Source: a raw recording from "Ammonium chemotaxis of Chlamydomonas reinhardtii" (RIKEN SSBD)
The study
The authors use a Petri dish assay to test how swimming green algae respond to an ammonium gradient, comparing wild-type strains, motility, phototaxis and ammonium-transport mutants, and AGG1 transgenic lines.

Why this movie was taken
It compares CC-124 lines #6 and #13 expressing AGG1-3xHA with their parent CC-124 (agg1-) and with CC-125 (wild-type AGG1). Six dishes of live cells are seen from above in colour, in 2 rows of 3; which strain is in which dish is not marked. Each dish has agarose blocks at left and right from the start. By the published protocol one block holds 21 mM NH4Cl and the other none, but which is which is not marked. Cells start at 10^6 per ml in ammonium-free liquid about 2 mm deep, under even white light, while a gradient forms by diffusion. Cells can also divide during the assay. Green is the algae's own pigment and reflects local cell density; single cells are not resolved. Bright glare is reflected light. 288 frames, 5 min apart according to the paper (no clock in the file), 0 to about 23.9 h; roughly 500 µm/pixel, estimated from the nominal 100 mm dish. The small compressed movie was enlarged 2x, colours unadjusted.

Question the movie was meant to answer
Does the distribution of cells relative to the two blocks change over a day, and does it differ between dishes in a way that could relate to AGG1?

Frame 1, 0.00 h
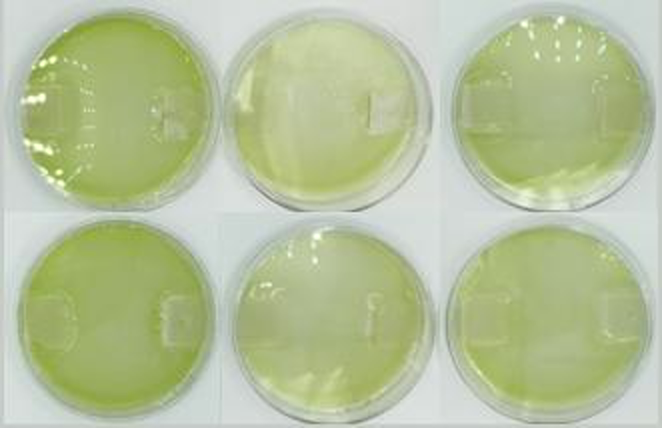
Each dish holds a population of Chlamydomonas reinhardtii, single-celled algae that pull themselves through the liquid with two beating flagella and steer by adjusting that beat. Ammonium is a preferred nitrogen source, so swimming toward it could bring cells to food. As ammonium leaks from one agarose block, the question is whether cells bias their swimming along the gradient. Diffusion covers about a centimetre in several hours, so the cue should begin steep and local, then spread. In other work, AGG1 influences the sign of phototaxis, and agg1- CC-124 tends to swim away from light; the AGG1-3xHA lines test whether restoring the gene also changes the ammonium response. Even light should limit directional phototaxis.

At the start, cells occupy the whole pool in every dish, and their chlorophyll shows no consistent gathering at either block. The blocks look paler, probably because they displace suspension. Denser pigment along several rims may reflect deeper liquid at the wall or some cells already collecting there. The two left-hand dishes look greener and the upper middle one palest, but glare and lighting contribute, so this is not yet a strain difference. Each dish is best judged against its own starting pattern.

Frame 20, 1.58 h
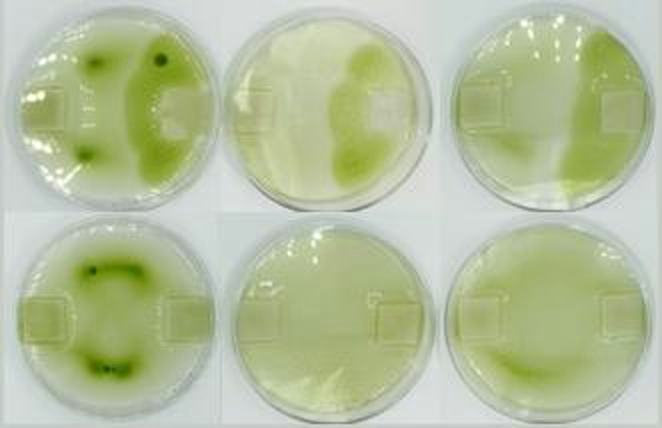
Cells in all three upper dishes now redistribute strongly toward the right block, as expected if it is the ammonium source. In the upper left dish they begin gathering beside it by about 0.25-0.5 h, and the other two follow by about 0.8-1.1 h. The dense zone widens while the liquid outside it pales, so existing cells are moving in; division is too slow to explain this. Its sharp edge stands roughly 1.3-2 cm in front of the block by 1.58 h. In the authors' cell-free dye dish, the source dye also spreads about 2 cm in this time, as lobes beside the block, so slow flow of dense liquid probably carries the cue faster than diffusion. In the upper left dish a first compact clump forms inside the zone by about 1.4 h.

The lower dishes show no lasting gathering at a block. Cells briefly darken the edges of both blocks at about 0.6-1.2 h, most at the right block in the lower middle dish, then even out. The lower left population leaves the rim and forms two arcs between the blocks, with compact dark clumps by 1.58 h; the lower right forms a faint arc. Residual light gradients or bioconvection could drive this. The upper left dish shows similar patches, so both processes may coexist. Without strain labels, none of this can be assigned to AGG1.

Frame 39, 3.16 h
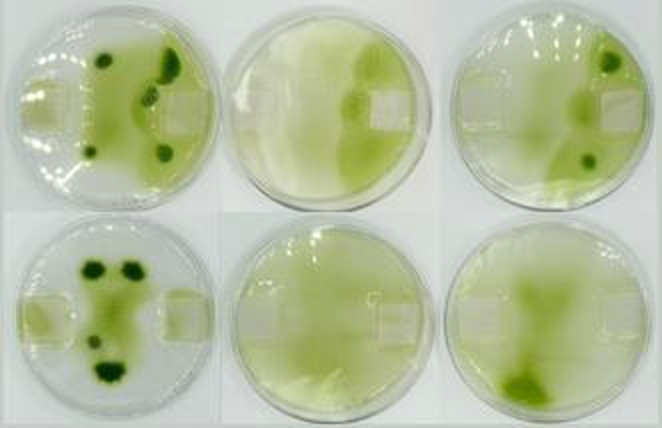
Two processes now seem to shape these populations: bias toward the right block and self-reinforcing clumping. All three upper dishes keep their right-sided bias. In the upper left and upper middle dishes the front facing the block draws back, from about 17 to 13 mm and 21 to 15 mm, while the upper right front stays near 13-14 mm. A detection limit set by spreading ammonium should move outward, as the dye front does in the authors' cell-free dish, so uptake, cell adaptation or local flow probably also matters. The zones are lobed around the block, resembling the lobes of that dye. After the first upper left clump, more condense inside the zone there from about 2.5 h and in the upper right at 2.6-2.9 h, while the upper middle stays diffuse.

Clumping does not need gathering at a block. A small upper right patch near the left block gathers by about 2 h but has faded by 3.16 h. The lower left arcs collapse by 1.8 h into compact masses that enlarge as the surrounding liquid clears. The lower right arc becomes one patch near the rim by 2.3 h. Bioconvection could do this, as crowded, dense cells sink and draw in others, though adhesion or light could contribute. The lower middle population only drifts slightly inward. Strains remain unassigned, so clumping cannot be linked to AGG1.

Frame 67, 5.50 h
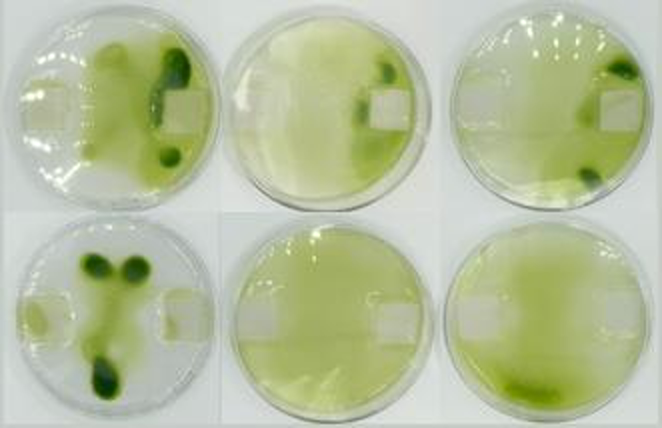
Clumping looks reversible and apparently depends on position. In the upper left dish, the two clumps far from the right block disperse, the lower by about 4.3 h and the upper between 4.75 and 5.5 h, while those beside the block persist and join along its edge. Most of their cells probably swam off, which argues against permanent adhesion, although a pale outlined patch marks where the upper clump stood and a few settled or adhering cells may remain in it. Ammonium may favour crowding near the source, or bioconvection may fail where too few cells arrive to sustain it.

The upper middle population now clumps too, first above the block by about 3.6 h, then beside it by about 4.75 h, so it was slower rather than unable. In the upper right dish, both clumps move to the rim, still flanking the block.

The lower left cells stay clumped without a block bias, and their small clump merges into its larger neighbour by 5.5 h. The lower right patch flattens along the rim and pales as cells spread, and the lower middle population becomes more even. Flow could also carry clumps. AGG1's role remains unresolved.

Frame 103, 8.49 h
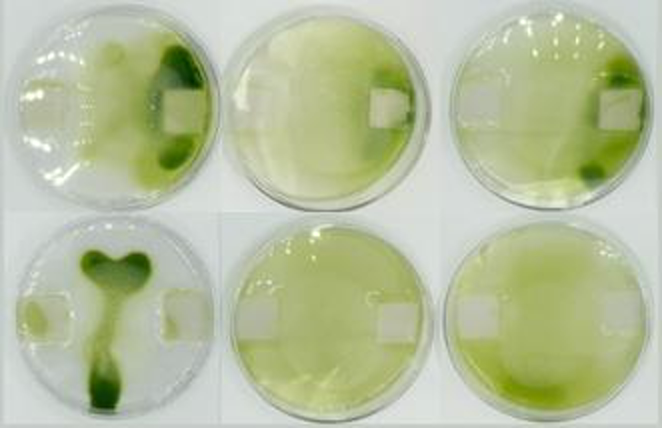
Bias toward the right block now outlasts tight clumping, which suggests that the two can be separated. In the upper middle dish, cells draw in against the block's sides by 6.5-7.0 h, then loosen into a diffuse halo by 8.5 h without leaving the area. The upper left clumps broaden around the block as the central suspension thins, so cells probably still join them. In the upper right dish, the upper clump spreads back from the rim toward the block, and cells also collect between block and rim. Ammonium probably still holds these populations, while local flow and crowding set their shape.

The lower left cells show that clumps also merge without a block bias. The upper pair fuses by about 7 h, and the lower clump reaches the rim by about 8 h. Inflow toward sinking, crowded cells could draw them together. The lower right patch spreads along the rim, and the lower middle population stays nearly even. AGG1's contribution cannot be judged.

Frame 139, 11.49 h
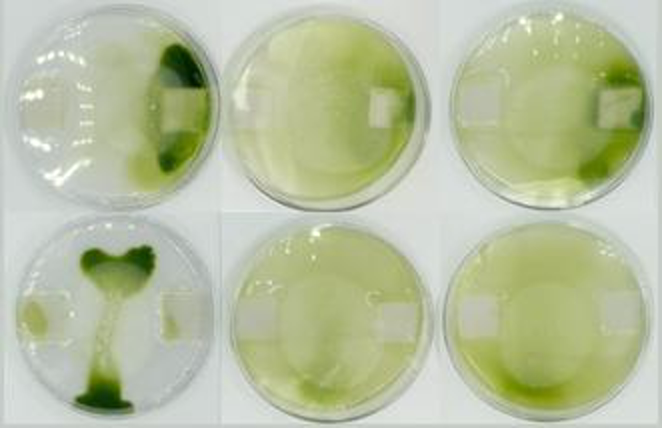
Cells keep their bias toward the right block in all three upper dishes, and dense packing still comes and goes within it. In the upper left dish, the central suspension thins further while cells pack along the block and rim; the clump below the block splits into dark spots around 9.5 h, then rejoins by 11.5 h. In the upper right dish, the lower clump holds until about 10.5 h, then loosens into a broad patch, so its cells are still mobile. The upper middle halo stays diffuse.

In the lower left dish, cells drain from the bridge toward both ends, leaving gaps. The lower mass spreads along the rim, and from about 10.5 h the upper mass grows a scalloped edge. Sinking crowds breaking into fingers could explain this, though local adhesion could too.

The lower middle population, nearly even until now, gathers faintly near the lower rim from about 10.5 h, between the blocks rather than at either. The lower right dish keeps its similar patch, so light or flow is likelier than ammonium.

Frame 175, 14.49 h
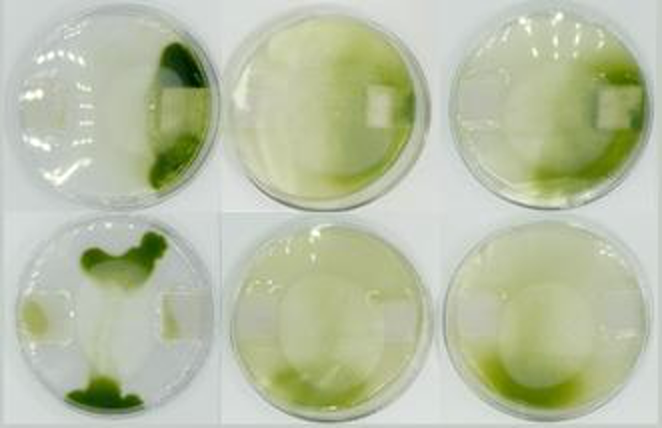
Cells now start to gather away from the right block, along the lower rim, most clearly in the upper right dish. From about 12.5-13 h its cells clear the half near the left block and build a band along the lower rim that joins the gathering at the right block. The right third of the dish keeps about half of the chlorophyll signal, while the left third falls from about 15 to 12% and the lower third rises from 32 to 39%. Redistribution explains this better than division alone, and it adds cells to the rim rather than to the block. The upper middle population begins the same shift more weakly at about 14 h. The upper left cells empty the centre further, and the diffuse patch below the block disappears as the clump beside it spreads to the rim.

The lower middle and lower right populations also gather more at the lower rim, still between the blocks. With the upper right band reaching there too, a shared light or flow cue may add to the ammonium response.

In the lower left dish the bridge thins, the lower mass flattens along the rim, and a lobe of the upper mass advances toward the wall, probably through crowd-driven flow. Small patches persist at both blocks, possibly trapped cells, so they show no preference. AGG1's role stays unassigned.

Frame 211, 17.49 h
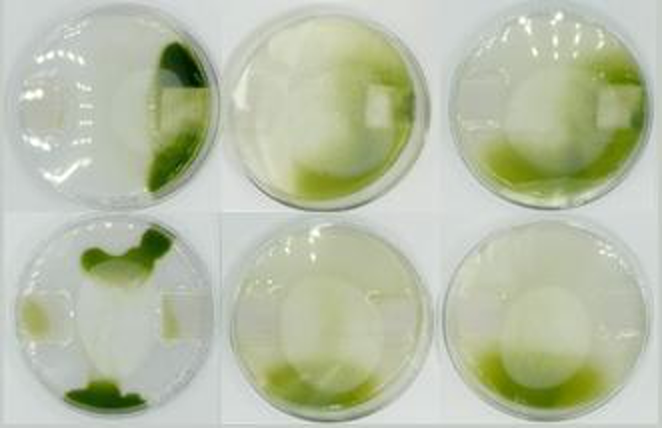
A second cue now competes with the pull of the right block. In the upper right dish, the band along the lower rim extends past the midline toward the left block's side: the left third's share of the chlorophyll signal rises from about 12 to 19%, while the right third's falls from about 51 to 43%. Cells remain around the right block, but ammonium alone would not carry cells away from it. In the upper middle population the left half and centre pale and the newly begun lower-rim band thickens throughout, while its right-block bias holds.

The lower middle and lower right populations also gather further there as their upper halves thin. A slight light gradient or shared flow could act more strongly as diffusion and uptake flatten the ammonium gradient. In other work, phototaxis and chemotaxis both show circadian rhythms in this alga [PMC8912731].

The dense clumps resist this shift. The upper left cells stay on both sides of the block, and the lower left's upper lobe reaches the wall by about 16 h as the bridge fades. AGG1 remains unassigned.

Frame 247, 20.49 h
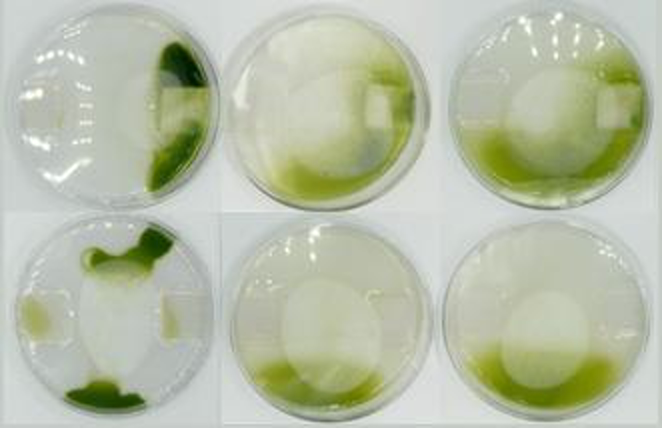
The lower-rim cue keeps gaining on the right block, but without replacing it. In the upper right dish, cells thin out between the centre and the right block while the rim band extends farther below the left block, forming a crescent; a smaller group stays around the right block. The upper middle population follows, with its band creeping leftward as the centre clears, yet cells still hug the block. Ammonium probably still holds these cells, with light or flow drawing others away.

The lower right patch spreads sideways into a similar crescent with no block bias, and the lower middle population loses its faint central streak. Four dishes sharing one direction favours an external cue.

The upper left clumps barely change. In the lower left dish, the smaller upper lobe hollows from about 18.5-19 h, leaving a thin outline; its cells probably drain into the neighbouring mass, while the outline may be settled or adhering cells. Tight clumps thus still exchange cells, though slowly. AGG1's role remains unassigned.

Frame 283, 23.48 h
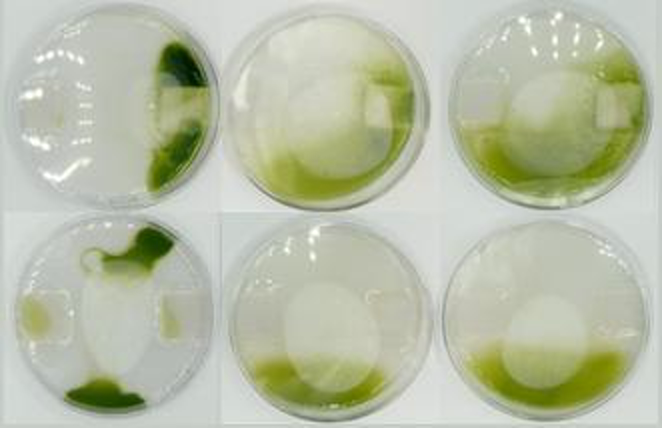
The system is settling into slow, opposing trends rather than a single endpoint. In the upper right dish, the packing against the right block loosens while cells fill more of the lower centre, and the right third now holds only about 35% of the chlorophyll signal against 25% in the left third. In the upper middle dish, cells thin out above the right block but hold beside and below it, as others spread farther along the lower rim toward the left block's side. The block's pull is probably weakening as diffusion and uptake flatten the ammonium gradient, though many cells remain there. The lower right crescent evens out on its right side and the lower middle band fills in slightly, consistent with a shared light or flow cue.

In the lower left dish, the hollow lobe empties further from its outer end, so its cells probably keep draining into the neighbouring mass. The upper left clumps hold steady.

After a day, the upper left and upper middle populations still clearly favour the right block, the upper right does so only weakly, and the lower three show no clear preference for either. That difference could relate to AGG1, but unmarked strains and single dishes prevent assigning it.

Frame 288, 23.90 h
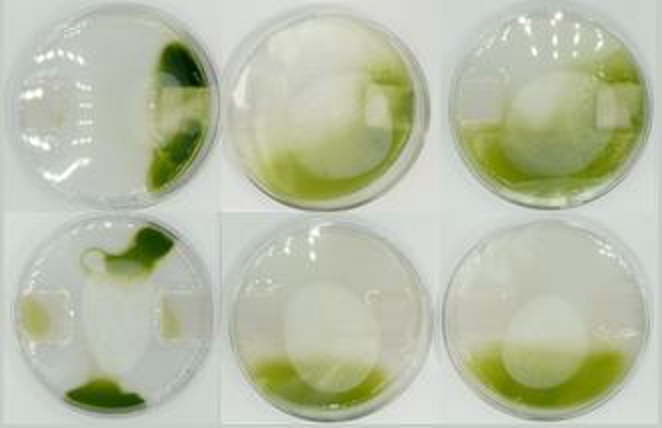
The populations hold almost steady over these last 25 minutes, with no clear net movement in any dish. Early on, a similar interval was enough for the upper left cells to begin gathering, so net migration is now far slower. Cells may still be swimming, with as many leaving each dense zone as entering it. Settling, adhesion or reduced motility could also hold the dense clumps in place, and single cells cannot be resolved to tell these apart.

The upper left population still clearly favours the right block, with about three quarters of its chlorophyll signal in that third of the dish, and the upper middle keeps about half there, consistent with a lasting ammonium response. The upper right retains only a weak excess on that side, because most of its cells lie in the lower-rim band. The lower dishes keep their gatherings away from the blocks. Seams between the dish backgrounds suggest that the views were assembled separately, so my "shared" light or flow cue need not have been one common field. The contrast between dishes could relate to AGG1, but without strain labels it cannot show that.

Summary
*Chlamydomonas* cells swim with two flagella, and cues that bias their swimming redistribute the whole population. Chlorophyll reports local cell density. Cells began spread through every dish. In the upper left dish they gathered beside the right block by 0.25-0.5 h, and in the other upper dishes by 0.8-1.1 h, while the liquid elsewhere paled. Movement therefore dominated over division, probably up an ammonium gradient carried partly by flow. Dense clumps formed, loosened and reformed within the gatherings. The bias lasted to 23.9 h in the upper left and upper middle dishes, but became weak in the upper right, where the right third held about 52% of the chlorophyll signal at 11.5 h and 35% at the end.

The lower populations showed no lasting block preference, only a brief darkening at both blocks near 0.6-1.2 h. Lower left cells collapsed into clumps between the blocks by 1.8 h, which fused and spread to the rim. Lower middle cells stayed nearly even until about 10.5 h. From then, a lower-rim gathering grew there; the lower right's earlier rim patch regrew from about 12 h, and the upper right and upper middle joined at about 13-14 h. Light, flow or dish tilt could cause this. The late pale central ovals are mostly reflection, since one also appears over the authors' cell-free dye dish, but liquid outside them cleared too.

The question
Partly. Cell distribution clearly changes: three populations gather around the right block and three do not, as the 5.50 and 11.49 h frames show best against 0.00 h. At 20.49 and 23.90 h the difference persists in the upper left and upper middle dishes, although a lower-rim band dilutes it in the upper middle and nearly hides it in the upper right.

The AGG1 part is not answered. Strains are unmarked, and four lines in six dishes leave the layout open. The rows might differ in strain or in treatment, such as blocks without ammonium. Nor is the right block confirmed as the source. The contrast is compatible with an AGG1 effect but cannot show one.

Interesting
1. Both left-hand populations clump most tightly, one at a block and one away from it. Clumping may thus be a strain or density trait separate from chemotaxis. Clumping is clear, its cause uncertain. Test labelled strains at matched densities without ammonium, and use side-view imaging to separate bioconvection from adhesion.

2. Four populations build or rebuild lower-rim bands after about 10 h, two while still gathered at the right block. A weakening gradient, circadian change or acclimation could let another cue win. The shift is clear, the explanation weak. Rotate dishes midway, level them, map the light, measure ammonium and repeat with clock mutants.

3. One lower left lobe hollows from about 18.5-19 h, leaving a thin outline, much as a dispersed upper left clump left an outlined patch at 5.5 h. Mobile cells may leave while settled or adhering cells remain. I am moderately sure of the hollowing, but not of its cause. Microscopy of the outline, with viability and flagellar staining, and gentle rinsing would test this.

